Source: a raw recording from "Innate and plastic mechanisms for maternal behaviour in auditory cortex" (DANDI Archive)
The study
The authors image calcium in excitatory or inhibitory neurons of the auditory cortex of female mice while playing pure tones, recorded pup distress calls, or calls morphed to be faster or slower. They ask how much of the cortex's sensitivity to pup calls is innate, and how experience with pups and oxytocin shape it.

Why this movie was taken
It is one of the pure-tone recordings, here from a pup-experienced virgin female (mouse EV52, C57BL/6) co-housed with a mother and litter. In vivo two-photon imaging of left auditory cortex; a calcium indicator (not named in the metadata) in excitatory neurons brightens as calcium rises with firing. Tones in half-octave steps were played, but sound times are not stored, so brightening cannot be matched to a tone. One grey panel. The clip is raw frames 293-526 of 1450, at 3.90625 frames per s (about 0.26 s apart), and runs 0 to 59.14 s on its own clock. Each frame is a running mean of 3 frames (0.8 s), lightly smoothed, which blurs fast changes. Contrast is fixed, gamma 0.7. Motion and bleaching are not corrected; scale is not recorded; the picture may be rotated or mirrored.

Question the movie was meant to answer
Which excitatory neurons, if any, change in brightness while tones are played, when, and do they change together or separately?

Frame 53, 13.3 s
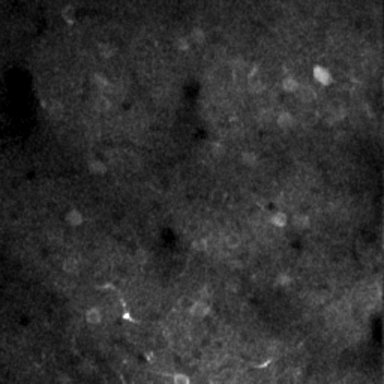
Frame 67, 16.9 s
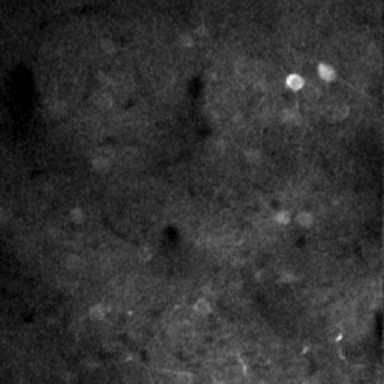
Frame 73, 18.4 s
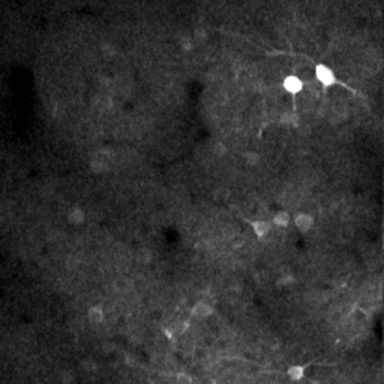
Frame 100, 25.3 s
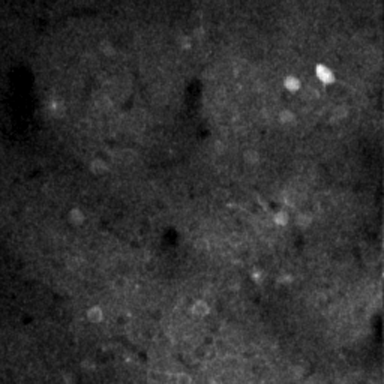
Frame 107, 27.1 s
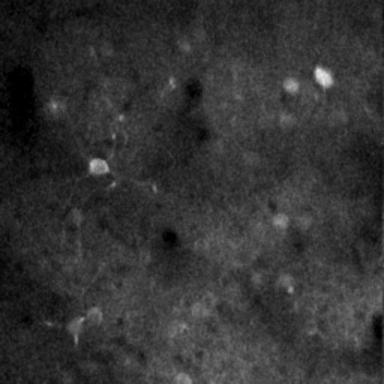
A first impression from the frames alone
Many different elements repeat about 100 frames (25.6 s, five tone-like cycles) after their first bout. The frames and notes give a run of pairs at nearly the same lag. They are: large neuropil rises at 12.3/37.9 and 32.8/58.4 s; upper-edge soma 13.3/38.4; right-hand lower-edge neuron about 18.2/44.2; branched structure right of the lower-left ring 22-23/47.6-48; tapered body left of that ring 26.6/52.0; right pair member 27.9/53.5-54; small soma below the pair 29.7/55.6; lower-edge cell 32.5/58.4 (weaker the second time). Each pair alone is unremarkable. Together they suggest that the stimulus order partly repeats, or that the network returns to the same series of states after five cycles. The left-hand, left-edge, round and triangular neurons do not follow this lag, and the pairs were picked after the fact, so chance plus the 5.1 s rhythm could produce part of it.

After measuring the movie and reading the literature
Some cells re-fire, perhaps from repeated tones
In one mouse's hearing cortex some of the same cells light up again about 26 seconds later, but equally after 20 seconds and more clearly after 46, and two other mice did not show it reliably; repeated or similar tones are the likeliest cause, but the tone order is unknown.

The test that would settle this, comparing activity with the tone order across all 1450 frames, cannot be run: no sound times are stored and only 232 frames are available. What follows concerns which cells re-fire, not why.

Auditory cortex neurons prefer certain sound frequencies, so cells should fire again when their tone, or a similar one, returns. The first reader saw many elements brighten again about 100 frames (25.6 s) after an earlier bout.

In EV52 this is partly there. Rises follow a 20-frame cycle. Of 31 automatically found regions active in at least two of 12 trials, 12 have a pair five trials apart, but 11 have one four apart and 11 nine apart. Lags 4, 5 or 9 together cover 21 of 31, against 14.8 expected (p=0.053). Five-trial similarity is 0.21 against 0.10 (p=0.019), but corrected for choosing among nine lags it is p=0.19, and it does not exceed four-trial similarity (p=0.21). Image blocks give p=0.11. The strongest recurrence is at nine trials (0.39; corrected p=0.005, but 0.13 at the strictest threshold; 3 of 3 pairs). By the reader's own criterion, lag 100 is not special. The hand-picked pairs exist but leave out bouts at other lags, and one lies near the largest movements.

It did not repeat in the two other tone movies by the region test (lag 5 p=0.47 and 0.62), and EV84 shares no region in its two nine-trial pairs. The test usually finds injected re-use (66-99 of 100 runs), though it can miss weak cases. EV84's block curve has suggestive peaks at 100 and 180 frames. Three pup-call movies have no 100-frame peak.

I think repeated or similar tones are the likeliest cause in EV52 (about 75%). A list of about nine tones, octave steps first and half-octave steps after, would predict lags 4, 5 and 9. It fits EV52 and EV84 nominally, but it was made from these data, its corrected p is 0.055-0.068, EV06 does not fit with the same start, and orders do not transfer between mice. I give the nine-tone list 40% and that order 20%. Chance grouping in a short excerpt remains possible. Averaging over 0.8 s and duplicated frames cannot explain it.

The record gives no order, and the paper could not be opened. The nearest paper opened, PMC7331716, already shows similarity depending on tuning with half-octave tones. Nothing biological is left as new.

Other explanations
Rivals are not all exclusive.
1. Pseudo-random list in which similar tones happen to lie 4, 5 and 9 trials apart in this excerpt. FOR: 0 of 2 replicates by ROI test, no transfer between mice. AGAINST: 3 of 3 nine-trial pairs match in EV52. About 35%; this is part of the 75% for stimulus repetition.
2. Chance plus the 5.1 s rhythm after selective pairing. FOR: lag 5 corrected p=0.19, 21 of 31 ROIs vs 14.8 expected p=0.053, no replication; left-out bouts. AGAINST: lag 9 corrected p=0.005 (0.002-0.13 over thresholds). About 18% for the whole pattern, more for lag 100 alone.
3. Network re-entering a series of states without a repeated stimulus. FOR: a few bouts are off the trial phase; not directly testable. AGAINST: rises mostly trial-locked; five cycles not above four or nine. About 5%.
4. Motion or field-wide brightness. FOR: lower right-hand neuron's bouts lie near the largest movements. AGAINST: structure survives registration, removal of the field mean and dropping trials 18 and 23. About 2%.
5. Processing. The 3-frame running mean blurs 0.8 s and cannot make a 20-46 s recurrence; no frames are duplicated (smallest frame difference 3.45 grey levels). Excerpting is the real risk: 12 of about 72 trials, 3 nine-trial pairs. A single plane also brings neurites and passing fibres into the ROIs. Below 1% for duplication or averaging.

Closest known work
Nearest: PMC7331716 (opened, selected passages). Two-photon imaging of mouse A1 with half-octave tones, 3-48 kHz, 4-6 s apart; locally mixed tuning, signal correlation falling with difference in best frequency. Same: tone type, pace, species, similarity depending on tuning. Differs: tone identity known; no recurrence analysis. Left as new: nothing biological, only a hint about this recording's tone list.

PMC12685297 (opened, selected passages): repeats of one tone recruit varying sparse co-tuned ensembles. Same: partial re-use of cells. Differs: random two-tone presentation, holographic stimulation.

PMC4697675 (opened): local auditory-cortex responses fall into a few discrete states. Same: similar patterns on different trials. Differs: complex sounds and a circuit model, no recurrence in time.

PMC8387235 (opened, passages): auditory cortex located with pseudo-random tones.

PMC7269667 and PMC5614559 (listed in a check, not opened): locally mixed frequency tuning.

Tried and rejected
First trial-matrix run gave NaN because of zero-variance dark blocks; fixed in a check. Octave similarity (lags 1, 8, 10): p=0.77 in EV52, 0.58 in EV84, 0.005 in EV06, so not a common feature. Free tone orders fitted on EV52 did not transfer, and cross-mouse response size did not agree at cycle 9; cycle 8 gave a negative correlation (rho -0.75, p=0.03), one of seven lengths tried. My first draft said that the most responsive trials of EV52 and EV84 fall on neighbouring tone ranks; the counts in a check do not bear this out (EV52's top two differ by two ranks; EV84's top three are ranks 7, 4, 5), so it is withdrawn. The record was read before the trial analysis was finished; it held no tone order.

